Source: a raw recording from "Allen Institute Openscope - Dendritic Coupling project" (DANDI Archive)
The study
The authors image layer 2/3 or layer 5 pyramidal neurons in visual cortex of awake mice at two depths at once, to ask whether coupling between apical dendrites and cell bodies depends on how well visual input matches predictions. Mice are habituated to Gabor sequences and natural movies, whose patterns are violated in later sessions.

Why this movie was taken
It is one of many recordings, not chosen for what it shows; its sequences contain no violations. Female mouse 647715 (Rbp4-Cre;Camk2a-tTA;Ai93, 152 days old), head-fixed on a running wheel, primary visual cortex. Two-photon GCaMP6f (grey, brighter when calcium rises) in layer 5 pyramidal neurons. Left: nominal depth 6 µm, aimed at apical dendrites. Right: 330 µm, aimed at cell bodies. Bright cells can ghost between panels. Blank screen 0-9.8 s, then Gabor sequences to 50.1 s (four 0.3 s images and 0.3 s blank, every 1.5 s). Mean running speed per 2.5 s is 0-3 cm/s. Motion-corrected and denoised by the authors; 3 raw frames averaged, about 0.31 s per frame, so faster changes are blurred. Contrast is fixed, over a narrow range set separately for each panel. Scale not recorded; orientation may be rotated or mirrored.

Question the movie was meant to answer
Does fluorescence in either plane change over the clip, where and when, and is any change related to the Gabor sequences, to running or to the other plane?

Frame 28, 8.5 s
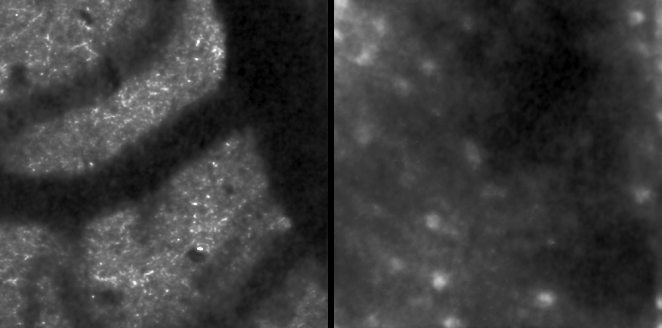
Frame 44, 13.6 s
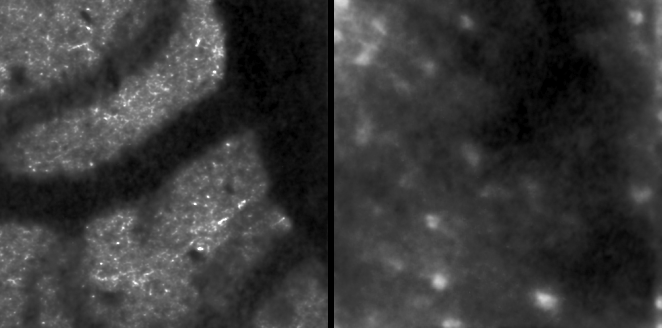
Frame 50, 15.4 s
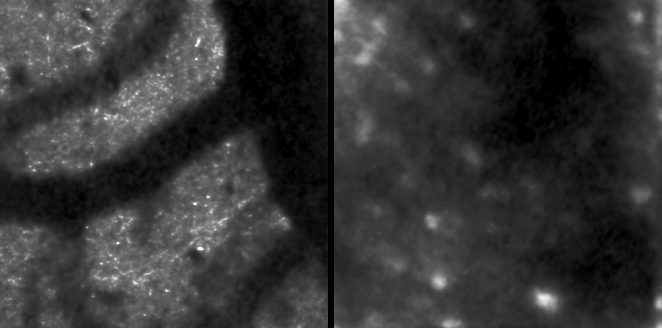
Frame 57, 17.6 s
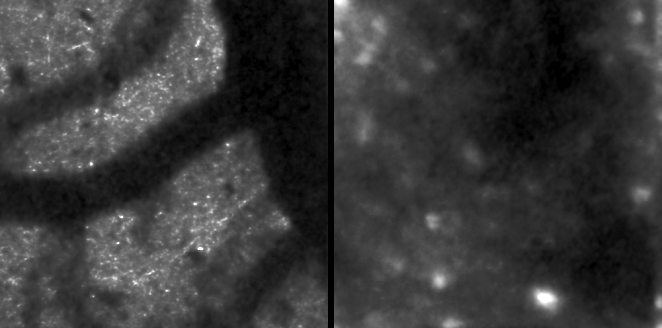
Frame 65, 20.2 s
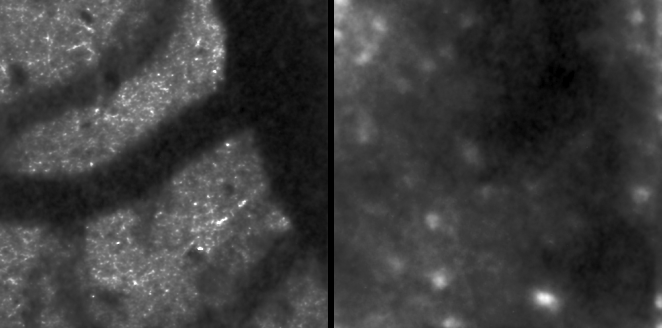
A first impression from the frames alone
One deep cell and one distant tuft branch repeatedly brighten together, first on the blank screen. Seen: the branch rises with the cell at about 8.5, 11.3, 12.3, 14.2, 17.3, 19.5, 23.3-23.6 and 29.6 s, with no comparable branch event between bursts. The positions differ between panels, so direct ghosting is unlikely. Established: back-propagating bursts or dendritic calcium spikes link soma and tuft. Inference: they are two compartments of one neuron; common input to two cells remains possible. The deep profile could be a trunk rather than a soma.

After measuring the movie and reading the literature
One deep cell, patchy co-lighting near the surface
In one awake mouse, a deep visual-cortex cell lit up eight times and a tiny patch near the brain surface brightened within a third of a second in all eight, but by very different amounts; the patch may be part of that cell's distant dendrites, which was not traced.

Whether these two signals come from one neuron was not and cannot be tested here: nothing is traced, and only denoised 50 s clips are available.

A layer 5 pyramidal neuron sends its apical dendrite up to a tuft in layer 1. Somatic bursts can invade the tuft, and tuft calcium spikes can drive bursts (established). The first reader saw one deep profile and one superficial branch brighten together.

The observation holds for one cell, one patch and one clip. The deep profile bursts eight times between 8.5 and 29.6 s, first on the blank screen. A short superficial process 65 px away peaks within one frame of all eight, each time above anything in 91 quiet frames. Only four of eight pass a strict blind detector, and all four detected patch events fall on cell bursts. Shifting the cell's onsets never reproduced the run of matches. Sites chosen on half of the bursts predicted the other half for this patch and one other in 4 of 4 splits, and for a third in 3 of 3; two more patches did not hold up well. Ghosting lies elsewhere and the tissue was steady. A brighter neighbouring branch pair coincides twice but has its own events.

Much speaks against simple whole-tuft coupling. Patch size does not follow the cell's rise (Spearman 0.05, n=8), and different bursts favour different patches, more than quiet-frame noise explains. One variably reached tuft would do this; so would several neurons of one assembly. Denoising, frame averaging, slight z-shifts and indicator history could produce part of the variation in size, though hardly its timing to within a frame.

One next-day event is compatible: the process's largest event falls in the frame of the counterpart cell's only large burst. But at least five other deep cells fire then, about 5% of tissue sites rise as much, the best-matching site is elsewhere, and most patches do not reappear. The day before, the cell is outside the field.

I put two compartments of one neuron at about 65%, shared input at about 25%. Soma or trunk, and the direction of spread, are undecided. Locking to Gabor sequences is not established: a window chosen afterwards gave 5 of 7 onsets, a Rayleigh test p about 0.36.

No paper for the dataset was found. Soma-tuft coincidence in awake V1 layer 5, with fading of many somatic events and no dependence on vision, is published (PMC6974354). Only event-by-event patchiness within one neuron would be new, at about 10%.

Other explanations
(a) Two or more neurons sharing input, or a partner cell: about 25%. For: patches take turns between events; low patch-to-patch correlation next day and the day before. Against: no C-only events and no other recorded deep cell with C. Neurons outside the field or depth cannot be excluded.
(b) Axon or bouton of the same cell: about 7%; Rbp4 axons can reach layer 1 (established). Not distinguishable here.
(c) Ghosting, neuropil, motion or focus: about 2%. Ghost elsewhere, annulus change <= 2.2, shifts <= 0.35 px.
(d) Chance from searching: about 1%. One-off pairs reach r 0.7-0.9 by chance, and blind matching of C to ROIs on the cell's flanks gave only p 0.014-0.02 among 49 pairs; held-out tests argue against chance.
(e) For variable patch size only: not excluded. The authors' denoiser, small z-shifts of a thin process, 3-frame averaging and indicator history could produce some of it; the quiet-frame null does not contain signal-dependent noise.
(f) Visual drive: not established. 5 of 7 later onsets fall within 0.35 s of a sequence start (shift null 0.033; window chosen afterwards), but a window-free Rayleigh test gives p about 0.36. The first burst is on blank screen. Running 0-3 cm/s, no pattern.

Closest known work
Nearest, opened in passages: PMC6974354 (Francioni 2019). Same: V1 layer 5, awake mice, GCaMP, soma and tuft, darkness and visual stimulation; nearly all tuft events accompany somatic ones, about 40% of somatic events attenuate before the tuft, coupling unchanged by vision or locomotion. Different: traced neurons; sibling branches correlate at 0.92 and branch-specific events are under 3%, while the patches here correlate at 0.1-0.5 on frame differences (a different statistic). Left as new: only the event-by-event patchiness, and only if the patches are one neuron.
Others opened in passages: PMC13537764 (frontal cortex, mostly global or hemi-tree events, cites Otor 2022 for independent hemi-trees), PMC13612898 (tuft transients usually span large regions), PMC10860604 (not simultaneous). Beaulieu-Laroche 2019 read only as cited in PMC6974354: 73.4% of somatic events paired with dendritic ones.

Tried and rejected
Pair (222,222)/(242,203) as partner: rejected, independent events.
Ghosting of the cell into C: rejected, ghost near (220,303).
Motion/focus as cause of timing: rejected.
Blind correlation ranking as proof: uninformative, null 95th percentile r 0.84.
Whole-tuft replication next day: failed apart from C and a spot near D; map overlap peaks at that frame but is tiny (r 0.083, SD 0.025).
Patches E and F as reliable members: not held up in split halves.
Sequence locking: not established.
The three movies of other mice were not opened, because this pair cannot exist there; generality is untested.

